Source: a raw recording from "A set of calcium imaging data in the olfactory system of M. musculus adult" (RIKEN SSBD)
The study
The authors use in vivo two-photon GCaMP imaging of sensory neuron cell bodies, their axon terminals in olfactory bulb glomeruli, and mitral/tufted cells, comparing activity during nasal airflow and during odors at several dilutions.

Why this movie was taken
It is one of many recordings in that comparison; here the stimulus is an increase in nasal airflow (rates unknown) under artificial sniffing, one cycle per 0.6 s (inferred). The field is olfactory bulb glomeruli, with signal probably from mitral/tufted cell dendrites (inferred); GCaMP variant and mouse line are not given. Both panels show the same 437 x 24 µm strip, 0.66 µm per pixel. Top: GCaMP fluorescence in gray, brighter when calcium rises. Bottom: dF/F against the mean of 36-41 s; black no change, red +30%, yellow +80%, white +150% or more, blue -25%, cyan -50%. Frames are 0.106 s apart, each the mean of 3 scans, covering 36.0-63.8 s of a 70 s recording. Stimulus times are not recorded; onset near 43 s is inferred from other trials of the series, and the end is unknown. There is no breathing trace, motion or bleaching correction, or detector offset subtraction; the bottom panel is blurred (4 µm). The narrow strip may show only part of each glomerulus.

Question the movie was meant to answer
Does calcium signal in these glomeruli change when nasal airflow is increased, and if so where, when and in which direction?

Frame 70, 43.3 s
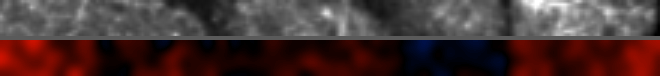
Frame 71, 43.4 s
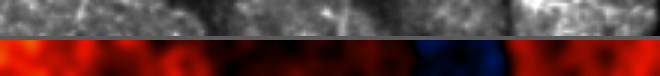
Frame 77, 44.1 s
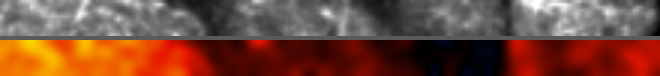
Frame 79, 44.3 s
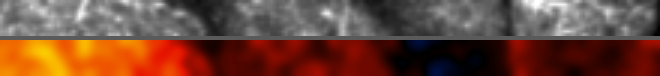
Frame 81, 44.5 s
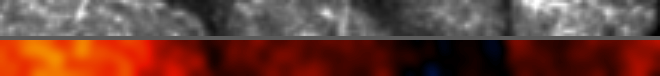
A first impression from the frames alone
The glomerulus that seems last in the sniff order is the first to show an enlarged crest, so it may follow the opposite airflow phase. Seen: the second crests at about 9% at 43.0-43.1 s, twice its earlier peaks, while the first and fourth are at or below baseline; they jump only at 43.3 s. Its crest lies about 0.3 s from the fourth's in a 0.6 s cycle, so lag and lead cannot be told apart. Inference: calling it a late glomerulus may be wrong. It could be driven by the opposite half of the artificial sniff, by a pressure change, or by a valve transient before the main flow step. Slow input or local inhibition gives the same antiphase in steady state, but explains an earlier onset less directly.

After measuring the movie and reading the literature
One glomerulus rises first when airflow increases
In the one airflow trial available, a smell-processing unit that normally peaks half a sniff away from two others brightened about a quarter of a second before them, but without an airflow record we cannot tell whether the airflow caused that first peak.

What cannot be tested comes first: there is one airflow onset, no flow or pressure record, and one sniff rate. The order of events below is measured; its cause is not.

Under artificial sniffing the calcium signal of these glomeruli ripples every 0.60 s. The first and fourth crest nearly together; the second crests about 0.3 s, half a cycle, away. That held before, during and after the airflow step and in the one other movie, an odour trial of the same strip (lags 0.27-0.33 s).

The reader's observation is real. At 43.0-43.1 s the second glomerulus reached about 8% on the colour scale against an earlier maximum of 4.2%, while the first and fourth sat near baseline until 43.3 s. Eight of ten tiles of the second passed their earlier range at frames 66-67; none of twenty tiles of the first and fourth did so before frame 70. Motion, repeated frames, the 0.1 s averaging and a bright spot at the edge do not account for it.

Is it more than this glomerulus's own variability? None of 23 pre-stimulus crests in the two movies was as large. Of all 84 control crests, three rose as much from their trough, but none stood as high above the preceding three seconds. So chance is unlikely but not excluded.

The simplest reading is that flow changed shortly after the fourth glomerulus's slot at 42.84 s, and the second was next in turn. A glomerulus merely trailing the same inhalation by 0.3 s should not have been first. That leaves drive by the opposite half of the sniff, or an earlier response to the same half. A late crest at 55.78 s fits opposite-half drive, but coincides with a transient in the third glomerulus.

Several measurements go against a clean reading. The second glomerulus began climbing at 42.5 s, as the first dipped below its earlier range in both trials, which suggests a switching transient in the air line. Its crest came one frame early for its slot. One comparable crest came after airflow ended (57.57 s).

The likely source, Iwata et al. 2017, could not be opened; papers citing it credit it with glomerulus-specific airflow rhythms and phase coding. The nearest paper opened, on single inhalations, reports diverse glomerular latencies and suppression by clean air. What is left as new is the order at an airflow step, seen once. Steps at several sniff phases, with pressure recorded, would decide it.

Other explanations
1. VALVE OR LINE TRANSIENT BEFORE THE MAIN STEP (about 25%). For: G2's climb starts at 42.5 s; G1's one-cycle mean sinks before onset in both trials at the same clock time, to -5.2% here (pre-range -5.0 to 3.6) and -7.0% in the odour trial (pre-range -2.4 to 2.7). Against: the dip is marginal in the main movie, G4 does not share it clearly, and G2 does not rise in the odour trial.
2. COINCIDENTAL LARGE SPONTANEOUS CREST (about 20%). For: 3 of 84 control crests rise as much from their trough (51.0, 55.77, 57.57 s) and odour-trial crests at 54.39 and 59.8 s come close (8.4, 8.66%). Against: 0 of 84 as large relative to the preceding 3 s and 0 of 23 before stimuli. The 55.77 s crest may itself be stimulus-linked.
3. FIXED LAG OR LOCAL INHIBITION SHAPING G2 PHASE (about 7%). For: explains steady antiphase; in the odour trial G2 drifts up after G1's response ends, and G1 dips as G2 rises. Against: G1 dips more in the odour trial with no G2 rise; does not naturally give an earlier flow-driven onset.
4. MOTION, FOCUS, SCAN TIMING, AVERAGING OR DISPLAY ARTEFACT (about 3%). Shift under one displayed pixel, whole G2 affected, both panels agree, G3 and gap next to it do not rise at the crest; a 35 ms scan and 0.106 s average are shorter than the lead. A slight focus change limited to G2 cannot be wholly excluded.

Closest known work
NEAREST OPENED: PMC6597857 (Short and Wachowiak 2019; passages): glomerulus-specific input latencies after inhalation (197-321 ms, 25th-75th percentile), wider latency range in mitral/tufted cells, and phasic suppression by clean-air inhalation. Same: sniff-locked diversity that could give 0.3 s offsets. Differs: single inhalations at 0.25 Hz, no flow step. Left as new: only which glomerulus is first at an airflow step, seen once.
PMC7378796 (Ackels et al. 2020; passages): in awake mice tufted and mitral cells depolarise in exhalation and inhalation phases respectively. Same: opposite phases in one bulb. Differs: by cell type, not glomerulus; no flow step.
PMC8059884 (passages): diverse inhalation-linked glutamate input latencies per glomerulus, decreases with clean air; no flow step.
PMC3027679 (passages): nasal flow rate reshapes rat bulb unit and field responses; no glomerular onset order.
PMC12506969 (passages): mouse bulb detects airflow; interneuron imaging, not this order.
PMC3610170 (passages): sniff-locked signals in clean air across the bulb; no antiphase glomerulus found in passages read.
PMC3626767 (title and opening only): retronasal versus orthonasal odour input maps. PMC13116878 (opening only): stable basal glomerular activity, partly airflow-driven. PMC6596515 (Wu et al. 2017, airflow patterns in bulb): not available.

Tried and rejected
Bottom-edge hot spot as sole source: rejected, top half of G2 alone reaches 10.3/12.6% against a pre-maximum of 6.3%. Dependence on region outline: rejected, four outlines agree. Motion and duplicated frames: rejected. Bleed-through from G3: rejected at onset, G3 is flat. My first comparison with about 220 'non-airflow' frames stopped at frame 160 of the odour trial and so left out its large crests at 54.39 and 59.8 s; replaced by all 84 control slots. Odour trial as replicate of airflow order: rejected, G2 does not respond there. Phase difference of about 0.1 s between trials: too close to one frame to use. Lag versus lead from the steady oscillation: not separable at one cycle length.

